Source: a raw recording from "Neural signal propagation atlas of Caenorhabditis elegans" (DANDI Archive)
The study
The authors activate single head neurons of C. elegans one at a time with light while imaging calcium across the head, to measure how activity passes between neurons and compare this with the anatomical wiring.

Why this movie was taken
It is one excerpt from one of many recordings (113 wild-type-background animals) made to build the atlas; it was not chosen for what it shows. Worm 16 is an immobilized, awake young adult of strain AML462, with nuclear GCaMP6s (brighter when calcium rises) and the light-activated actuator GUR-3/PRDX-2 throughout its neurons. Left: fluorescence; small spots are neuronal nuclei, much larger blobs probably not neurons. Right: change from the first 7 s, orange up, blue down, saturating at +/-100%, each frame averaged with the one before; movement gives paired orange and blue edges. A ring marks the laser's aim from 3 s before each pulse, red during it. Two-photon pulses: RMER 7.5-8.0 s, OLLR 38.3-38.8 s. A flash only during a pulse can be artefact. Each frame is a maximum projection of about 25 planes, 2 per second, 0-59 s; depth is lost, and motion and bleaching are uncorrected. Scale not recorded; the view may be rotated or mirrored.

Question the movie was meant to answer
Does calcium change in the targeted neuron or in other neurons after each pulse, and if so where, when and in which direction?

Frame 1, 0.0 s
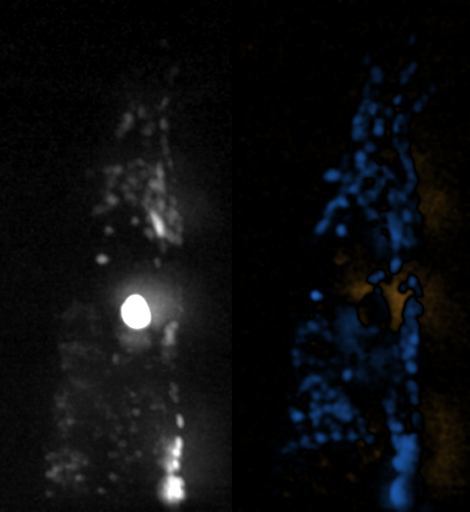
The head nervous system of *C. elegans* is at rest before any stimulation. Its neurons, clustered mostly in ganglia around the pharynx, exchange signals through chemical synapses, gap junctions and released neuropeptides. Calcium enters as neurons depolarize and falls back when they quiet, and nuclear GCaMP6s follows this with a lag of about a second or more. The nuclei narrow toward what is probably the nose, crowd into likely nerve-ring ganglia, and continue in a row along one edge that may be the retrovesicular ganglion and ventral cord. The large saturated oval is probably not a neuron, and the faint speckle further back may be gut granules.

Light acting through GUR-3/PRDX-2 should depolarize first RMER, a GABAergic motor neuron of the head muscles, then OLLR, a mechanosensory neuron of the lips. The test is whether calcium changes there or in their partners.

No cell is targeted yet. Nearly all nuclei read below their own 7 s average, while the surrounding haze reads above it. Such uniform dimming with opposite-signed background is not brain-wide low calcium; this single depth sweep, with no earlier one to average it with, probably catches many nuclei poorly. Bright nuclei near the rear edge may have high resting calcium or simply more GCaMP.

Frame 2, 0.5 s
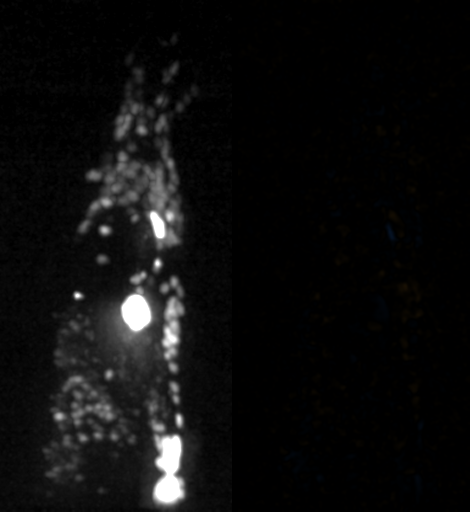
The nervous system is at its resting level, with no sign of activity spreading before the first pulse. Nuclei throughout the head, and along the row that may be the retrovesicular ganglion and ventral cord, now stand out sharply and lie close to their 7 s average. The faint traces left, such as the slight deficit at the bright elongated nucleus behind the nerve-ring ganglia, are flicker-sized.

The step from 0.0 s is too broad and fast for physiology. Whole groups of nuclei appear, including those around the large oval, and the speckle further back, probably not neuronal, sharpens with them. GCaMP6s in separate neurons would not rise together this fast and then hold at baseline. The two depth sweeps simply sample these nuclei differently, so the step carries no calcium information.

The strongly differing resting brightness among nuclei could reflect either calcium or reporter level. RMER is not yet targeted, so this frame is a better pre-stimulus reference.

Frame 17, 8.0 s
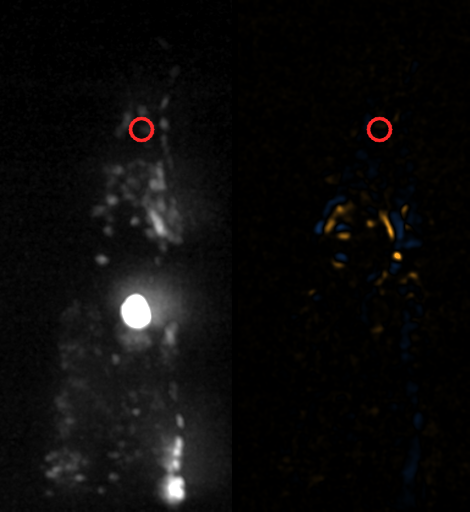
RMER is being driven now, but it shows no calcium rise yet: in the volume taken as the laser came on, its nucleus in the anterior group is at baseline, and the current volume misses it. A lag is expected, since calcium must enter, reach the nucleus and bind GCaMP6s, so this neither confirms nor excludes activation.

The strongest change is around the dark gap behind the nerve-ring ganglia, probably where a pharyngeal bulb sits. Nuclei flanking it carry paired gain and loss, mostly gain on the inner side, so the tissue has probably shifted inward. This began by 7.0 s, before the laser fired, so RMER cannot have started it; a pharyngeal or head-muscle movement is likely. A compact gain just behind the elongated nucleus fits displacement, because that nucleus has moved forward by roughly a third of its width. Slight loss along the probable ventral cord fits displacement or focus better than inhibition.

Alternate volumes repeatedly lose the same nuclei, probably through scan direction, so RMER and other anterior cells are best judged in every second volume.

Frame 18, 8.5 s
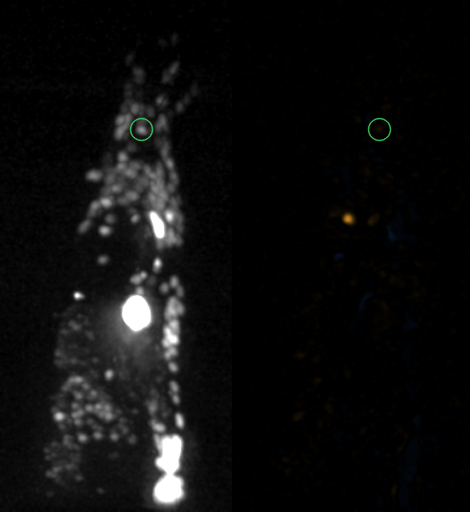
One neuron at the rear of the nerve-ring ganglia switches on within half a second of the end of RMER's pulse. Its nucleus, almost dark before and barely visible at 8.0 s, is now about four times brighter, as a compact gain without a matching loss. It lies across the gap from the elongated nucleus, where tissue moved at 8.0 s, but its neighbours have already returned to their starting positions, so displacement does not explain it, and it outlasts the laser, so a flash does not either. Calcium has probably risen there. RMER may have driven it, or the twitch that began before the pulse may have, and its identity is unknown.

RMER itself is only about 20% above its average, within its own earlier range, so its activation remains unproven while nuclear GCaMP6s may still be lagging.

The tissue around the probable pharyngeal bulb has moved back almost completely, which fits a brief pharyngeal or head-muscle twitch. The gain behind the elongated nucleus has vanished too, so it was displacement. The many nuclei that reappear along the probable ventral cord reflect the alternating volumes, not recruitment.

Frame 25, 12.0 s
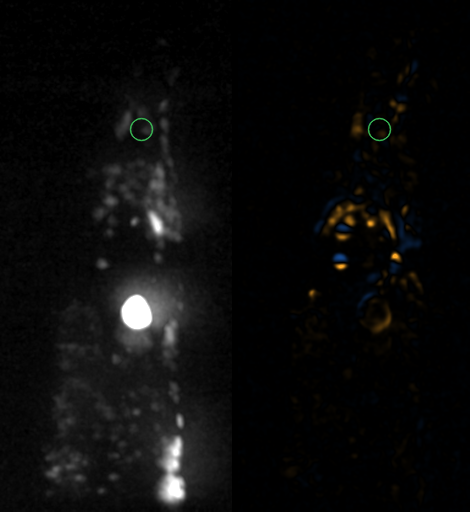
The neuron that lit up just after RMER's pulse still holds raised calcium, now easing from about four to just over three times its resting level. It stays visible as a separate nucleus even while the tissue shifts, and this slow decline fits a nuclear GCaMP6s transient.

A second cell is joining: an elongated nucleus or pair flanking RMER, on the side away from the probable ventral cord, brightens from about 9.5 s and reaches about 1.7 times its baseline by 11.5 s without a clear matching loss. Calcium is probably rising there before RMER, whose own gain stays below 20% at its rear edge and proves nothing yet.

The tissue around the probable pharyngeal bulb is drawn in toward the bulb, and unlike the brief twitch near 8 s this shift holds. It appears by 9.5 s, strengthens to about 11 s and persists. Isolated nuclei beside the bulb move backward by up to half a nuclear width, while the nucleus behind the elongated one moves slightly forward. This suggests sustained muscle contraction. RMER acts on head muscles, but similar movement preceded its pulse, so timing alone cannot make it the cause. The probable ventral cord further back changes little, so there is no sign of brain-wide activation.

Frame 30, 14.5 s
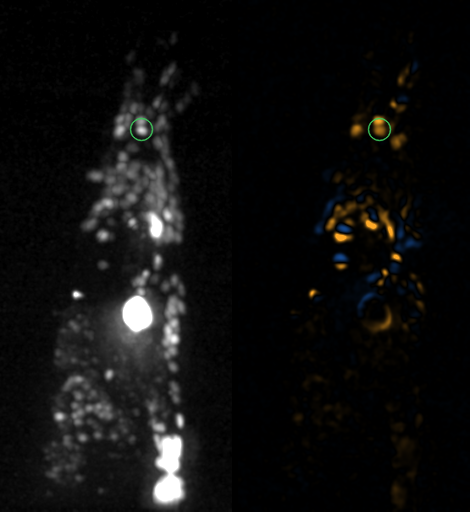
RMER is very probably raising calcium, beginning about four and a half seconds after its pulse ended. Its nucleus reaches about 1.5 times baseline at 12.5 s and 2.2 times by 14.5 s, across most of its area and without a matching loss, which argues against displacement, and the timing against a laser flash. The delay does not by itself argue against direct drive: targeted neurons in two other animals of this dataset also began to rise about four to eight seconds after their pulse. Network or spontaneous input remains possible.

A nucleus just in front of RMER rises with it, to nearly three times baseline, as does the flank toward the probable ventral cord and, more weakly, a nucleus nearer the nose. The opposite flank had already risen, so a simple spread outward from RMER is not shown. RME neurons form gap junctions with each other and with several nearby neurons [PMC5083064], but these cells are unidentified.

The neuron that lit up at 8.5 s is fading, to about twice baseline, as expected for a transient. The contraction around the probable pharyngeal bulb holds. The faint, diffuse gains along the rear ventral cord remain unproven.

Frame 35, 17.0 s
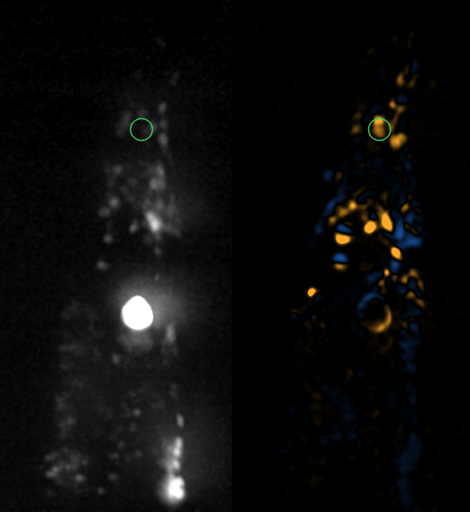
RMER still holds raised calcium about nine seconds after its pulse, steady at about 2.2 times baseline from 14.5 to 16.5 s. Such a slow course fits a nuclear GCaMP6s signal and not a flash. The nucleus just in front reaches about four times baseline at 15.5 s. Both flanks stay raised, about twofold away from the probable ventral cord and two- to threefold toward it. The apparent fading of the former is small once the nucleus is followed as it shifts, so these neighbours still rise together, though their identities are unknown.

The neuron that switched on just after the pulse is back near its resting level by 15.5–16.5 s, so its transient lasted about seven seconds.

The tissue around the probable pharyngeal bulb eases at 15.5 s, then is drawn in again by 16.5 s. The elongated nucleus and its neighbour gain strongly next to losses on the outer side, so displacement is the likelier cause.

The probable ventral cord's switch from weak gain to loss at 17.0 s is not inhibition: this volume is unusually dim, and the non-neuronal speckle fades with it.

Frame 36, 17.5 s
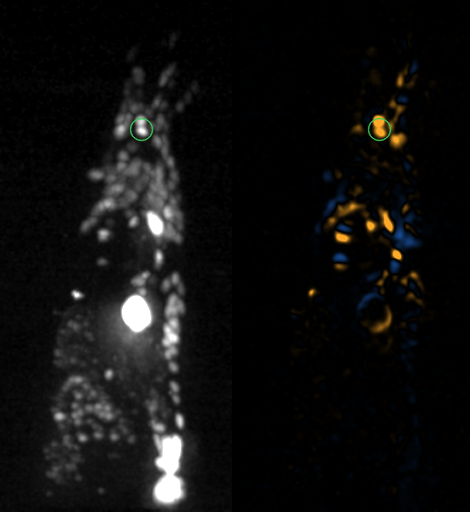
RMER holds raised calcium about nine and a half seconds after its pulse, and the level has stepped up to about 2.8 times baseline. RMER and the nucleus just in front, now almost five times baseline, stand out as two distinct bright nuclei without a matching loss beside them, so the rise is not yet turning over. Both flanking nuclei stay raised, the one toward the probable ventral cord about threefold and the opposite one nearly twofold. The latter's gain looks weaker only because the nucleus has shifted, so there is no good evidence yet that these neighbours behave differently.

The tissue around the probable pharyngeal bulb stays displaced, its paired gains and losses nearly unchanged, which fits a held contraction.

The probable ventral cord returns almost to baseline as its nuclei and the non-neuronal speckle reappear together. That recovery is too uniform to be neuronal and supports the earlier view that the loss was not inhibition.

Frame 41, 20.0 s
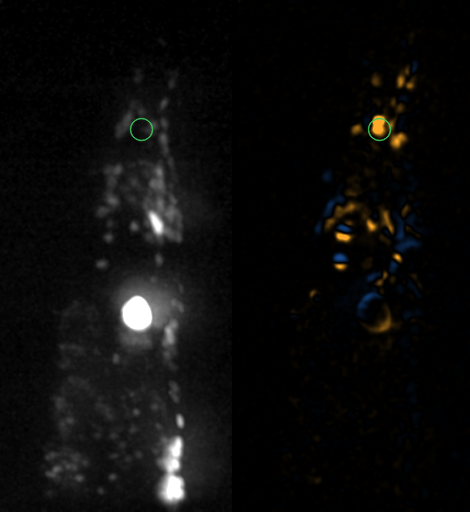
RMER reaches its highest calcium so far, about three times baseline at 19.5 s, twelve seconds after its pulse. Its gain and that of the nucleus just in front, over five times baseline, have merged into one full patch without a matching loss. RMER disappears from the current volume only because alternate volumes miss it; it was bright in the volume before. Such a sustained rise suggests continued depolarization or slow nuclear clearance, but does not say whether the laser caused it.

Both flanking nuclei stay raised, about threefold toward the probable ventral cord and almost twofold on the other side. Nearer the nose, a nucleus on the cord side peaks at about twice baseline at the same moment, and an isolated one brightens gradually from about 18.5 s. Several anterior neurons are therefore active together, which fits shared input or coupling, but their identities and any link to RMER are unknown.

The contraction around the probable pharyngeal bulb largely holds. The gain at the elongated nucleus weakens along with its neighbouring displacement signals, supporting movement over calcium there. The probable ventral cord stays near baseline.

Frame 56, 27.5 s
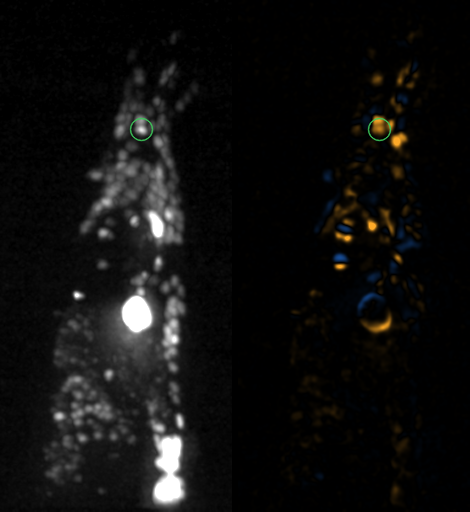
RMER's calcium rise is easing slowly, nearly twenty seconds after its pulse. Its gain fluctuates, recovering near 25 s, and by 27.5 s it is about 2.3 times baseline, down from about three at 19.5 s; the nucleus just in front falls further, to under three from more than five. A gradual fall fits ending depolarization plus slow nuclear clearance, but small focus changes could add to it. The flanks now diverge: the one toward the probable ventral cord reaches about four times baseline, while the opposite one drops after 24.5 s to about 1.2. These neighbours are therefore not one tightly coupled unit.

At the front of the nerve-ring ganglia, a neuron on the cord side climbs steadily to about 1.6 times baseline, a slow ramp without a matching loss. OLLR, the nuclei just behind it and an isolated nucleus beside the ganglia instead dim by a quarter to a third. This could be falling calcium or a depth shift of that side.

The isolated nucleus nearer the nose remains modestly raised. The contraction near the probable pharyngeal bulb holds, with a brief extra shift at about 24–25 s. Faint gains along the rear ventral cord are shared by the non-neuronal speckle, so they are unlikely to be neural activity.

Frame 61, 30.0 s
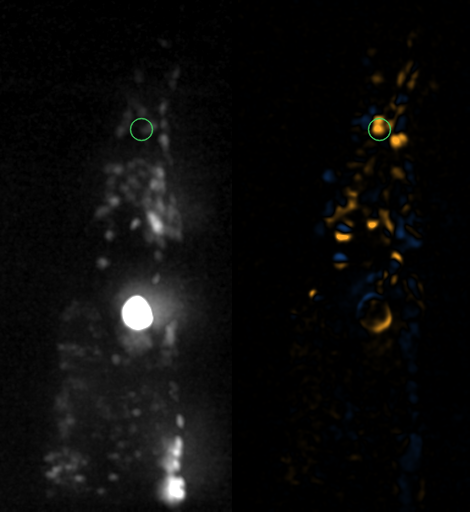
RMER probably still holds raised calcium 22 seconds after its pulse. Its gain, dimmer at 27.5 s, strengthens again from about 28.5 s and is still compact and strong at 30 s, so my reading of a gradual fall toward rest was premature. A partial second rise is possible, but a small focus change could produce the same recovery. Activity this prolonged could include ongoing network or spontaneous input and cannot be assigned to the laser alone.

The flanking nucleus toward the probable ventral cord stays raised three- to fourfold, while the opposite flank is nearly back to baseline. That strengthens their divergence. The slight loss beside the opposite flank belongs to the nuclei just in front of it, which have dimmed since about 20 s, and is too easily produced by a depth shift to call inhibition.

The contraction near the probable pharyngeal bulb is partly changing: the large oval's rearward shift lessens by 29.5–30 s, while displaced nuclei in front keep their paired signals. The probable ventral cord moves to faint loss along its whole length as the non-neuronal speckle loses its gain, so movement or focus is likelier than coordinated neuronal silencing.

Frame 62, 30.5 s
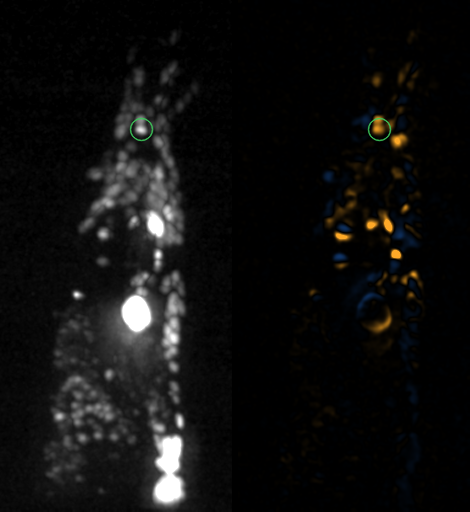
RMER probably still holds raised calcium more than 22 seconds after its pulse. Its nucleus is clearly bright again in this volume, and its gain stays compact, though a little weaker than half a second ago; that dip is no larger than its earlier fluctuations. The flanking nucleus toward the probable ventral cord remains raised more than threefold, while the opposite flank is at baseline. The second rise I considered at 30.0 s therefore gains no support, but a lasting plateau does.

The tissue around the probable pharyngeal bulb shifts slightly again. Just behind the elongated nucleus, a small nucleus gains strongly with a loss directly behind it, while the elongated nucleus gains beside a loss on its outer side. Both patterns fit displacement better than new calcium. The large oval remains displaced rearward, so the contraction has not released.

The many nuclei that reappear along the probable ventral cord reflect the alternating volumes. Their averaged signal stays at faint loss, showing no recruitment.

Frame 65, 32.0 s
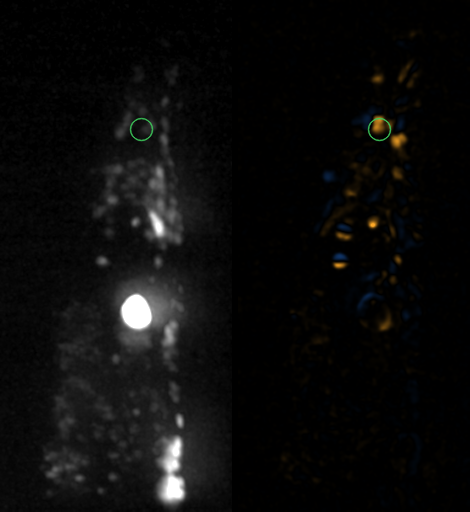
The tissue around the probable pharyngeal bulb partly relaxes toward its starting position, while RMER's probable calcium rise persists 24 seconds after its pulse. The relaxation is quick: by 31.5 s the gains at the elongated nucleus and the small nucleus behind it have largely collapsed, the nerve-ring signals have weakened, and the large oval's rearward shift has lessened. So many nuclei losing signal together within about a second fits movement, since nuclear GCaMP6s usually falls more slowly. Release is incomplete, because isolated nuclei beside the bulb still pair loss in front with gain behind.

This movement helps separate the candidates. The small nucleus beside the elongated one keeps a compact gain, though reduced, so calcium there is now more plausible but still unproven. RMER and the flanking nucleus toward the probable ventral cord dim only slightly, so their gains do not simply track this movement. The probable ventral cord drifts back toward baseline without recruitment.

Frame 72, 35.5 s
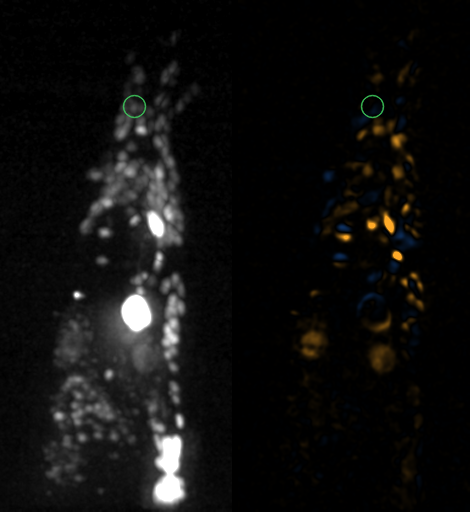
RMER's calcium rise eases further, 27.5 s after its pulse. It is now below twice baseline, and the nucleus just in front has fallen to about 1.6 times, even as the movement signals return, so displacement alone does not explain the fall. The flanking nucleus toward the probable ventral cord eases too but stays almost threefold. A nerve-ring neuron on the cord side has meanwhile climbed to about twice baseline since 20 s, so calcium is rising slowly in some cells while RMER's falls.

The tissue around the probable pharyngeal bulb shifts back and forth: it is displaced again by 32.5–33 s, eases at 34 s and is displaced again by 35–35.5 s. The gains at the elongated nucleus and the small nucleus behind it follow each shift, as expected for movement.

Two broad, diffuse gains emerge further back, the first in the speckled tissue from about 33.5 s, more than doubling by 35.5 s, and the second behind the large oval about a second later. Both are far larger than neuronal nuclei. Intestinal cells could be raising calcium in sequence if they express GCaMP, but gut movement or focus could also explain this.

OLLR, now targeted but not yet driven, sits about a quarter below its starting level, as it has since before 30 s.

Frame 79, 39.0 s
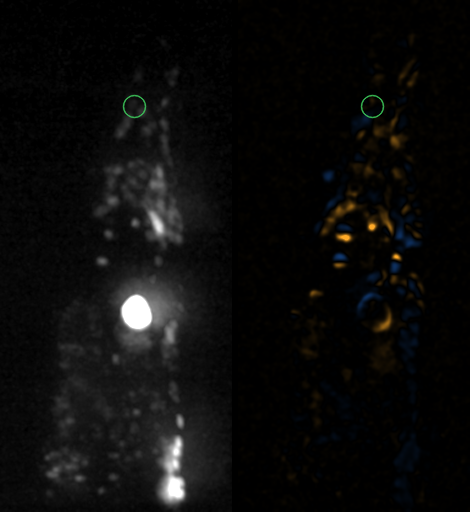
OLLR has just been driven, but shows no clear calcium response yet. Its nucleus, about a quarter below its starting level since before 30 s, returned to that level in the volume taken during the pulse, and the current volume misses it. A step during the pulse could be a laser effect or a depth shift, and nuclear GCaMP6s lags, so activation is neither shown nor excluded.

The tissue around the probable pharyngeal bulb is pulled inward again before OLLR's pulse. From 36.5–37 s, nuclei along its front gain signal on their inner side and lose it outside, forming an arc. The elongated nucleus keeps only a thin edge of gain, while the small nucleus beside it stays compactly bright, strengthening its calcium reading.

Both broad rear gains fade together over about three seconds, even as the oval's displacement strengthens. This favours a transient in gut cells over that movement, though focus remains possible. RMER's gain has fallen to about 1.5 times baseline, and its flank toward the probable ventral cord to about twice. Faint loss along the cord predates the pulse and recurs with dim volumes, so it is not OLLR-driven inhibition.

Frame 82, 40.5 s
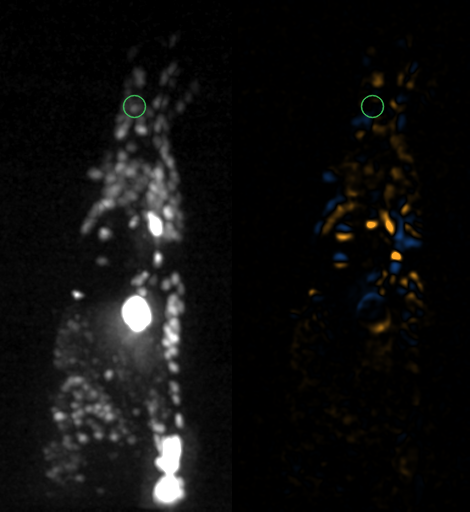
OLLR shows no convincing calcium response 1.7 s after its pulse. Its nucleus sits at its starting level, about a third brighter than just before the pulse, but it has not grown since the pulse itself. An early, small response is possible, yet the isolated nucleus nearer the nose gains over the same second, so a slight depth shift of the front of the head could explain both. Nuclear GCaMP6s can lag and RMER's rise took several seconds, so a delayed response also remains possible.

That nose nucleus gains signal from 39.5 s and holds it, with little matching loss. It may be the one that brightened after 18.5 s; because it already had a trace of gain at 39.0 s, a link to this pulse is unsupported. RMER's gain stays near 1.4 times baseline, while its flank toward the probable ventral cord has dropped to about 1.5, so that long-lasting rise is now ending.

The tissue around the probable pharyngeal bulb shifts again by 40.5 s: the inner arc weakens while the elongated nucleus gains beside an outer loss, which fits movement. Its small neighbour stays compactly bright, still a calcium candidate. The probable ventral cord returns to baseline by 39.5 s, confirming that its earlier loss was not inhibition.

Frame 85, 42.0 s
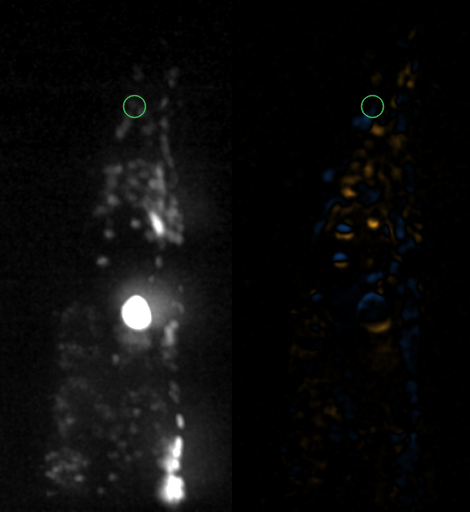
OLLR still shows no calcium rise about three seconds after its pulse. Its nucleus drops back to about a quarter below its starting level at 41.5 s, just as the surrounding tissue relaxes, so the small step that began during the pulse was more likely a depth shift than a response. The slight loss just behind it was already there before the pulse, so it is not evidence of inhibition by OLLR. Weak drive, poor actuator efficacy or a slower response all remain possible.

One nerve-ring neuron, at the front of the ganglia on the side away from the probable ventral cord, has brightened since 40.5 s to about 1.5 times baseline. It may be raising calcium two to three seconds after the pulse, but it does so during tissue movement.

The tissue around the probable pharyngeal bulb partly relaxes by 41.5 s. Gains at the elongated nucleus and the small nucleus behind it collapse together within one volume, faster than nuclear GCaMP6s usually decays. The oval and the isolated nuclei beside the bulb remain displaced, so release is incomplete. The nucleus nearer the nose fades over the same second, so its gain at 40.5 s was more likely movement than calcium. Faint loss along the probable ventral cord is again most likely movement or focus, not coordinated silencing.

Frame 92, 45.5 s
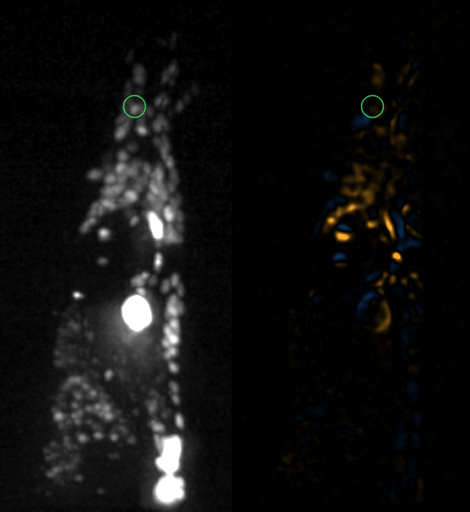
OLLR now begins to raise calcium, six to seven seconds after its pulse. Its nucleus climbs through successive volumes from about its starting level at 43.5 s to nearly 1.5 times that at 45.5 s, twice its level just before the pulse, as a compact spot that stays in place. This lag resembles RMER's, and targeted neurons in two other animals of this dataset also began to rise about four to eight seconds after their pulse, so a slow direct response is plausible.

Individual nerve-ring neurons also brighten. The one at the front of the ganglia that rose from 40.5 s holds about 1.6 times baseline, and one further back jumps from baseline at 43.5 s to almost twofold by 45.5 s, both without a matching loss. They rise as the tissue around the probable pharyngeal bulb is drawn in again, but their gains persist once that shift is allowed for, so calcium is likely there. The broader patchy gain around them could still be movement or focus.

The elongated nucleus and the small one behind it gain at 42.5–43 s, fade by 44 s and gain again, too quickly for typical nuclear GCaMP6s decay. The probable ventral cord fluctuates around baseline, without sustained recruitment.

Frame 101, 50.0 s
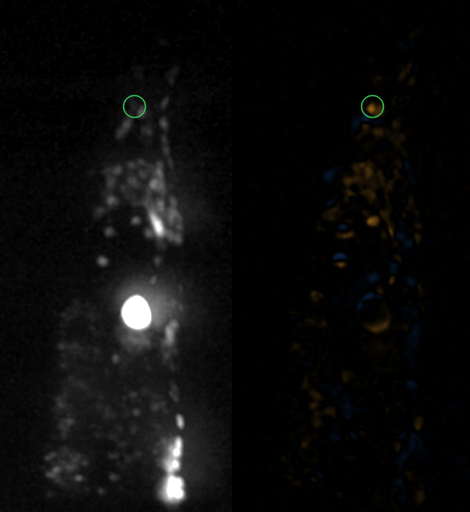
OLLR is clearly raising calcium, about 11 seconds after its pulse. Its compact gain grows steadily to about twice its starting level by 48–50 s, nearly three times its level just before the pulse, while displacement around the probable pharyngeal bulb weakens overall. The loss just behind OLLR belongs to neighbouring nuclei that had dimmed long before, so it does not point to a shift of OLLR itself. Like RMER's, this rise is slow; network input or spontaneous activity remains possible, but the timing also fits a delayed response to the laser.

The tissue around the bulb relaxes by 47 s, is pulled back briefly at 48 s and relaxes again by 48.5 s, taking the gains at the elongated nucleus with it. The nerve-ring neuron that jumped at 45 s peaks near 47.5 s at about twice baseline and then eases, and the one at the front of the ganglia also declines. Their gains outlast the relaxation, so these are probably calcium transients in individual neurons; the fainter gain around them could still be focus.

The elongated nucleus's small neighbour brightens compactly by 49–50 s, so its earlier dimming was not a lasting fall in calcium. Loss along the probable ventral cord at 50 s coincides with a dim volume and does not show inhibition.

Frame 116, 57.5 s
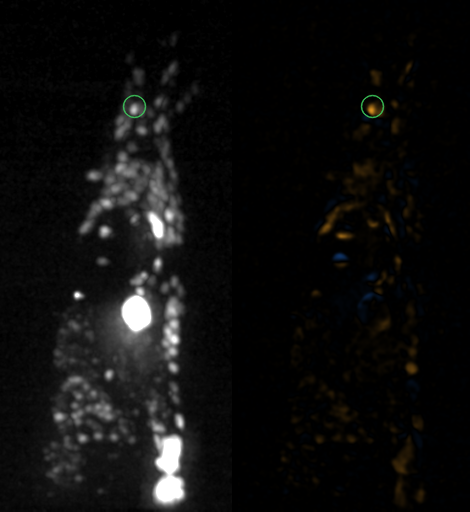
OLLR holds raised calcium nearly 19 seconds after its pulse, at a plateau of about 2.5 times its starting level from 53.5 s. Its gain stays compact throughout the interval, while the pull on the tissue around the probable pharyngeal bulb surges at 51 s, eases by 54–55 s and returns at 56 s, so movement does not explain it. The loss behind OLLR has nearly gone because the nuclei there have recovered toward their starting brightness, which argues against bleaching as the cause of their dimming. The late, slow build-up still leaves network input or spontaneous activity as possible contributors.

RMER has meanwhile come back close to baseline, about 46 seconds after its pulse began to act. Nerve-ring neurons also lose most of their gain, keeping a weak patch at the front, so their shared activity was transient. The elongated nucleus's small neighbour fades after 52.5 s, even when displacement returns, consistent with falling calcium.

One nucleus in the probable ventral cord gains compactly by 57.5 s, about 30% above baseline; this may be a local calcium rise but is little more than its earlier flicker. Diffuse gains further back are shared with the non-neuronal speckle, which favours movement or focus over recruitment.

